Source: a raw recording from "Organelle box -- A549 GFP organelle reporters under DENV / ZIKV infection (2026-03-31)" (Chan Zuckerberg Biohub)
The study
Live A549 human lung adenocarcinoma cells, each well carrying one GFP-tagged organelle marker, were imaged in 3D every 6 h on a spinning-disk confocal. Wells were uninfected (two replicates), Dengue-infected or Zika-infected. The collection allows organelles and cell form to be compared across these conditions; nobody chose this field for what it shows.

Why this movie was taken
It is one of 9 TOMM20 fields from the Zika well (D2); fields of a well may overlap and are not independent replicates. Left panel: GFP-TOMM20, marking the mitochondrial outer membrane, as a maximum projection that may not span the whole cell depth, with gamma 0.7 and fixed contrast; the brightest parts can saturate. Right panel: label-free phase of the same field, one plane, reconstructed from brightfield. Scale 0.352 µm per pixel. There are only 4 frames, at 0, 6, 12 and 18 h after the first; filming began a few hours after virus was added, exact time and dose not given. No channel reports which cells are infected. Cells can move, divide or detach unseen between frames. Bleaching, drift and focus are uncorrected.

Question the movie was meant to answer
Do the mitochondrial network and the shape, number or arrangement of cells change over 18 h in a Zika-infected well, and if so how, compared with uninfected and Dengue wells?

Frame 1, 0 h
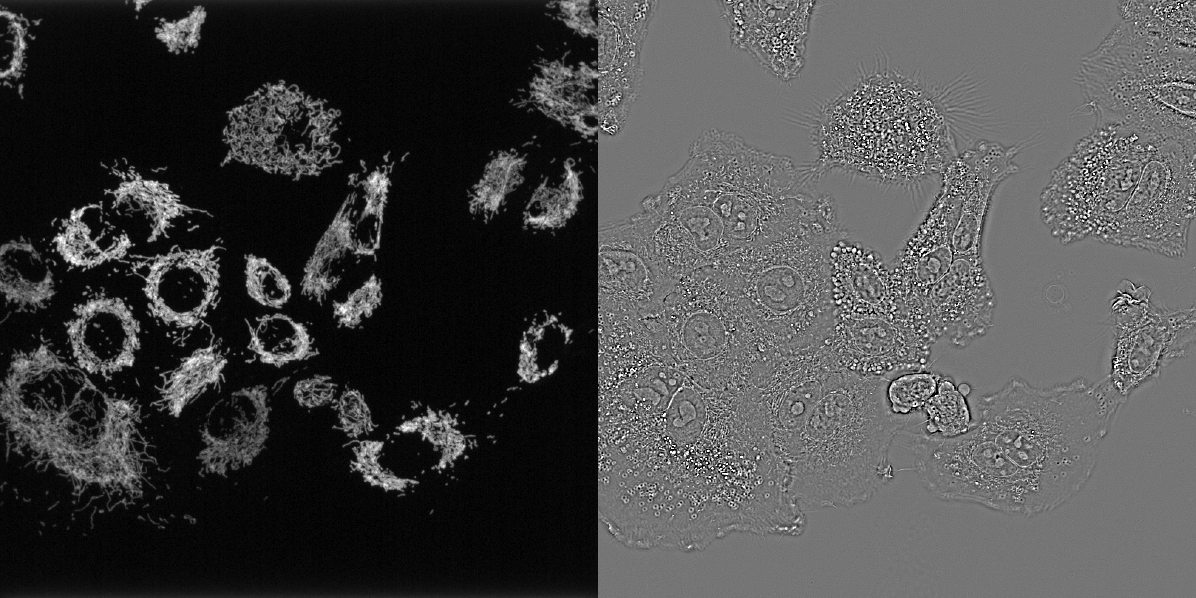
The A549 cells form a flat epithelial island with a few cells around it, and in each the mitochondria are drawn out along the cytoskeleton and continually remodelled by fusion, fission and motor transport. GFP-TOMM20, a receptor of the protein import complex, marks the outer membrane, so it reports where mitochondria are and how they are shaped, not whether they are respiring. In other work, Zika builds replication compartments from perinuclear ER, which contacts mitochondria. Flavivirus studies report both elongation and fragmentation, depending on virus and cell type, so either outcome is open here.

At this first time point the networks look intact. Most cells pack tubules densely around the nucleus, leaving a dark nuclear disc with short pieces and threads toward the periphery; the large spread cell at the island's edge sends out long filaments. One thick, granular cell beside the island is anchored by radial retraction fibres and holds curly, evenly dispersed tubules, probably because it is rounding or respreading around division. Two small, round, abutting cells still contain tubular mitochondria, which suits recently divided daughters better than dying cells, though a single frame cannot settle it. Several cells are rich in vesicles or droplets, but nothing here identifies which cells are infected.

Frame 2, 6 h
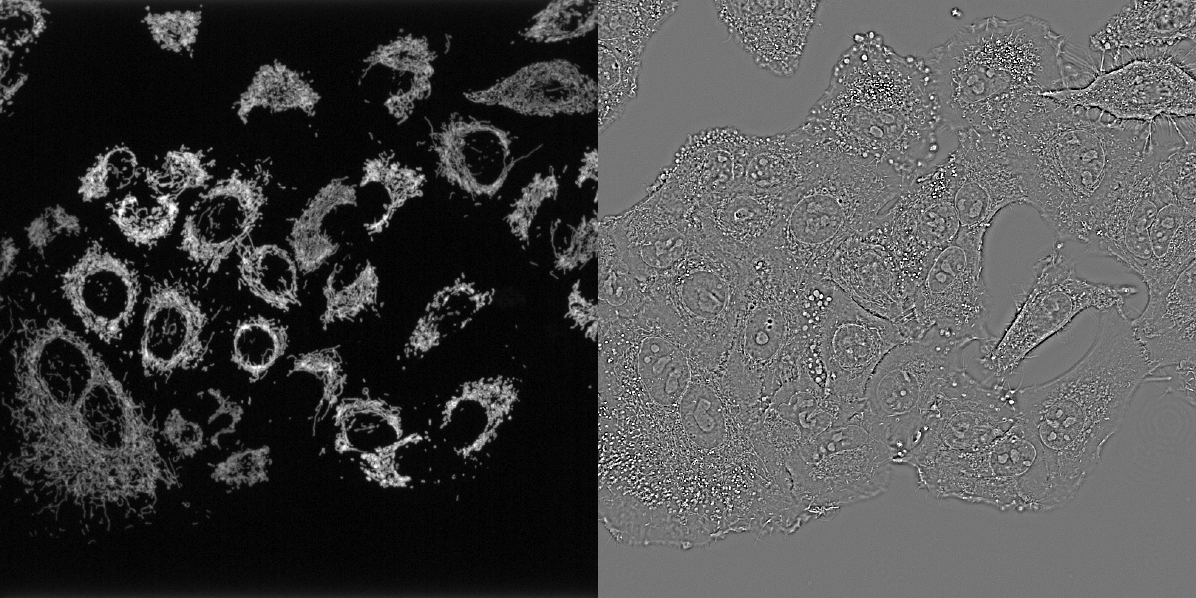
The island is still growing and spreading: its cells have advanced into open ground and joined neighbouring cells in one sheet, so cell-free ground falls from about 38% to 26% of the field. The sheet encloses a gap with a narrow, loosely attached cell inside, probably the cell that stood alone across the open ground at 0 h and has crawled about 30 µm. More separate mitochondrial networks are present than at 0 h, which fits division plus migration into the field, although no mitosis was caught. Flat, nucleated cells with tubular mitochondria occupy the round pair's place, with only a few small dense bodies left at their borders, so the pair probably respread, supporting the daughter-cell reading. Where the thick cell stood there is now a flat cell without radial fibres, its mitochondria gathered beside the nucleus; if it is the same cell, it has finished spreading.

Mitochondria remain mostly tubular and perinuclear, as fusion and fission in balance would keep them. The large edge cell keeps long filaments around two nuclei, while crowded cells at the island's upper left hold shorter pieces, perhaps from recent division or local stress. This variation is no evidence of a virus-driven shift, and nothing yet shows widespread cell death.

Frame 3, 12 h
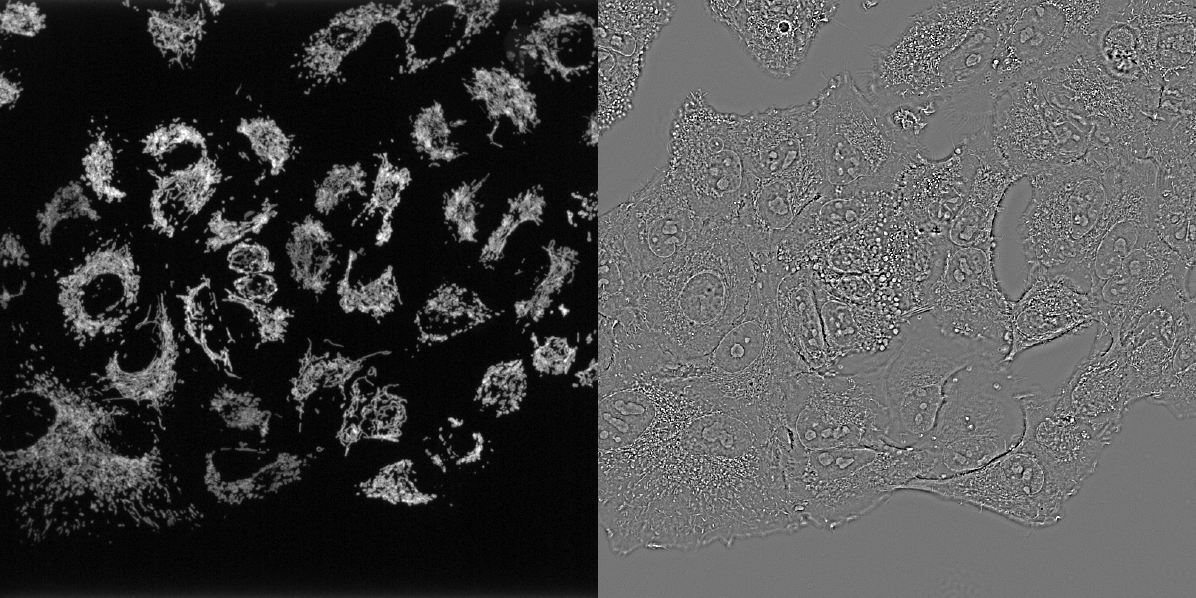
The island is still closing into a continuous sheet: cells along its upper border have spread into open ground, and the enclosed gap has narrowed and split as the narrow cell inside shortened and met its neighbours. Where the round pair stood at 0 h, two very thin, flat cells now share a border and hold long tubules, as respread daughters would. Near the centre, two small, abutting cells hold mitochondria as thin tubular shells. They are probably daughters soon after division, although mitosis was not caught and the vesicle-rich, crowded area around them leaves local stress possible.

The large edge cell has changed most in its network. Its long filaments have largely given way to shorter rods, radially aligned toward its free margin, as more fission or less fusion would produce. The rods are crisply separated and neighbouring tubules stay sharp, which makes a loss of focus less likely without excluding it. Other cells keep threads and perinuclear tubules, so this field shows no uniform switch. A rounded granular body with a faint, diffuse TOMM20 haze and a small vesicular remnant near the upper border may be dying cells, but losses remain isolated and cannot be tied to Zika.

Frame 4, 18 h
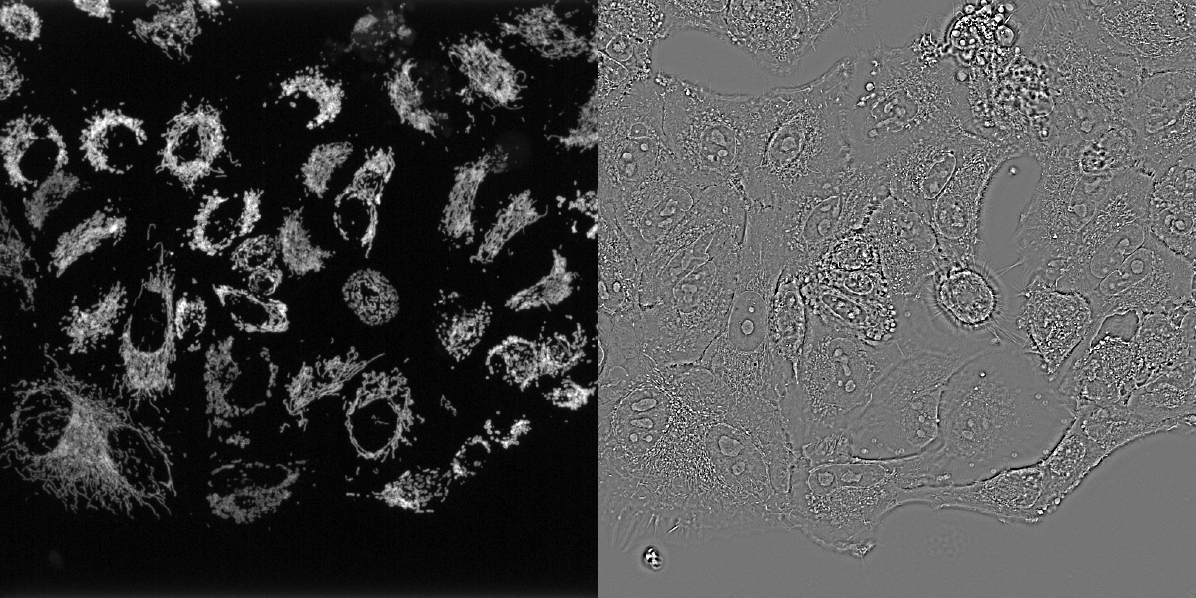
The epithelial sheet keeps filling in, but its behaviour now differs from place to place. Upper-border cells have reached their neighbours, nearly enclosing the open ground. The thin flat cells have spread over most of the lower part of the central gap, leaving its upper slit open. The large edge cell instead withdraws: its bright free margin is gone, radial streaks like retraction fibres mark where it lay, and its mitochondrial front sits about 7 µm further back. Beside the gap, a cell has rounded up with fine attachment fibres and short mitochondria dispersed across its disc. It is probably entering or in mitosis, when mitochondria are known to fragment (PMC3542011), though early detachment is possible. Near the top, a blebbed, vesicular mass with mostly faint, diffuse TOMM20 signal lies over and beside living networks, fitting death of one or more cells there or debris that settled. A second granular body with the same haze lies deeper in the sheet. Zika could contribute, but cells also die without infection.

The large edge cell again has long filaments around both nuclei, so the 12 h shortening was reversible or a focus effect, not progressive fragmentation. Several upper-left cells hold short, thick pieces while others keep threads, so remodelling remains cell-specific. The small central pair is still compact after 6 h, which weakens my fresh-daughter reading and favours crowding or stress.

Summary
A549 cells build an epithelial sheet by division, migration and spreading, while fusion, fission and motor transport along microtubules keep reshaping their mitochondria. At 0 h an island and scattered cells held mostly tubular, perinuclear networks. By 6 h the cells had joined into a sheet around a gap; a thick cell and a round pair were no longer seen, flat cells occupied their places, and no mitosis was caught. At 12 h the upper border had advanced, two thin flat cells shared a border where the round pair had been, and the large binucleate-looking edge cell showed short rods where long filaments had been. By 18 h its filaments were back while its free margin had withdrawn, a cell beside the gap had rounded up with dispersed mitochondria, and a blebbed mass near the top had only faint TOMM20 signal, probably through cell death. Cell-free ground fell from about 38% to 26, 21 and 17% of the field, and visible networks rose from roughly two dozen to more than thirty.

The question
The movie answers partly. Cell arrangement clearly changes: the island becomes a more crowded, mostly continuous sheet (0 to 6 h), and its upper border fills in (6 to 18 h). More networks are visible, through division, entry into the field or both. Mitochondrial shape changes cell by cell, with no sustained field-wide fragmentation, elongation or perinuclear collapse; the large edge cell's change at 12 h had reversed by 18 h.

The comparison fields show no clear Zika difference. Cell-free ground also fell over 18 h in three uninfected fields (47 to 29%, 52 to 37%, 41 to 20%), one Dengue field (46 to 24%) and a second Zika field (42 to 11%). The typical length-to-width ratio of mitochondrial pieces fell slightly here (3.0 to 2.8) and by a similar small amount in all five others; this measure did register the edge cell's 12 h change, but dense networks limit it. Rounded, mitosis-like cells and vesicle-rich cells also occur without infection, and one uninfected field holds blebbed bodies at 18 h. With so few fields and unmarked infection, a subtle effect or one confined to a few cells is not excluded. The time may also be short: in neural stem cells Zika fragmented mitochondria by 24 h and killed only after 48 h (PMC7785723), and A549 cells with intact RIG-I resisted Zika-induced death for days (PMC7349056).

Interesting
1. The large edge cell's mitochondria converge between its two nuclei at 12 and 18 h, when the nuclei lie farther apart than at 6 h. They may share one microtubule-organizing region, as in a binucleate cell, or two cells may overlap. Infection is a third possibility: in A549 cells Zika replication vesicles cluster on one side of the nucleus by 24 h, and in the related West Nile infection, where such clusters sit at the microtubule-organizing centre, mitochondria condense with them by 30 h (PMC13288479). Confidence is moderate for the pattern, low for the cause. Test: stain centrosomes, microtubules, membrane and double-stranded RNA; image every few minutes to see whether the 12 h shortening is real fission.

2. The lower right border changes form without retreating overall. Between 6 and 18 h its deep notch fills by about 16 µm and its far end advances about 19 µm, while the broad lobes become narrow cells along smooth, partly concave arcs and carry short mitochondrial pieces. Actomyosin cables may span between anchored points as the sheet advances, and fragmentation might accompany that tension. The border movement is fairly certain, the link weak. Test: image actin and myosin, then inhibit myosin or ablate the edge.

3. Vesicle-rich cells recur near the island's centre from 0 to 18 h, with a compact pair from 12 h. They could store lipid, be stressed, or be infected; Zika induces vacuoles in other cells (PMC7697661), yet vesicle-rich cells also appear in uninfected wells here, and Zika lowered lipid-droplet number in other human cells (PMC7381349). Confidence in any viral cause is low, and identity across frames is uncertain. Test: lipid and lysosome dyes, viral envelope staining, and counts in matched uninfected fields.

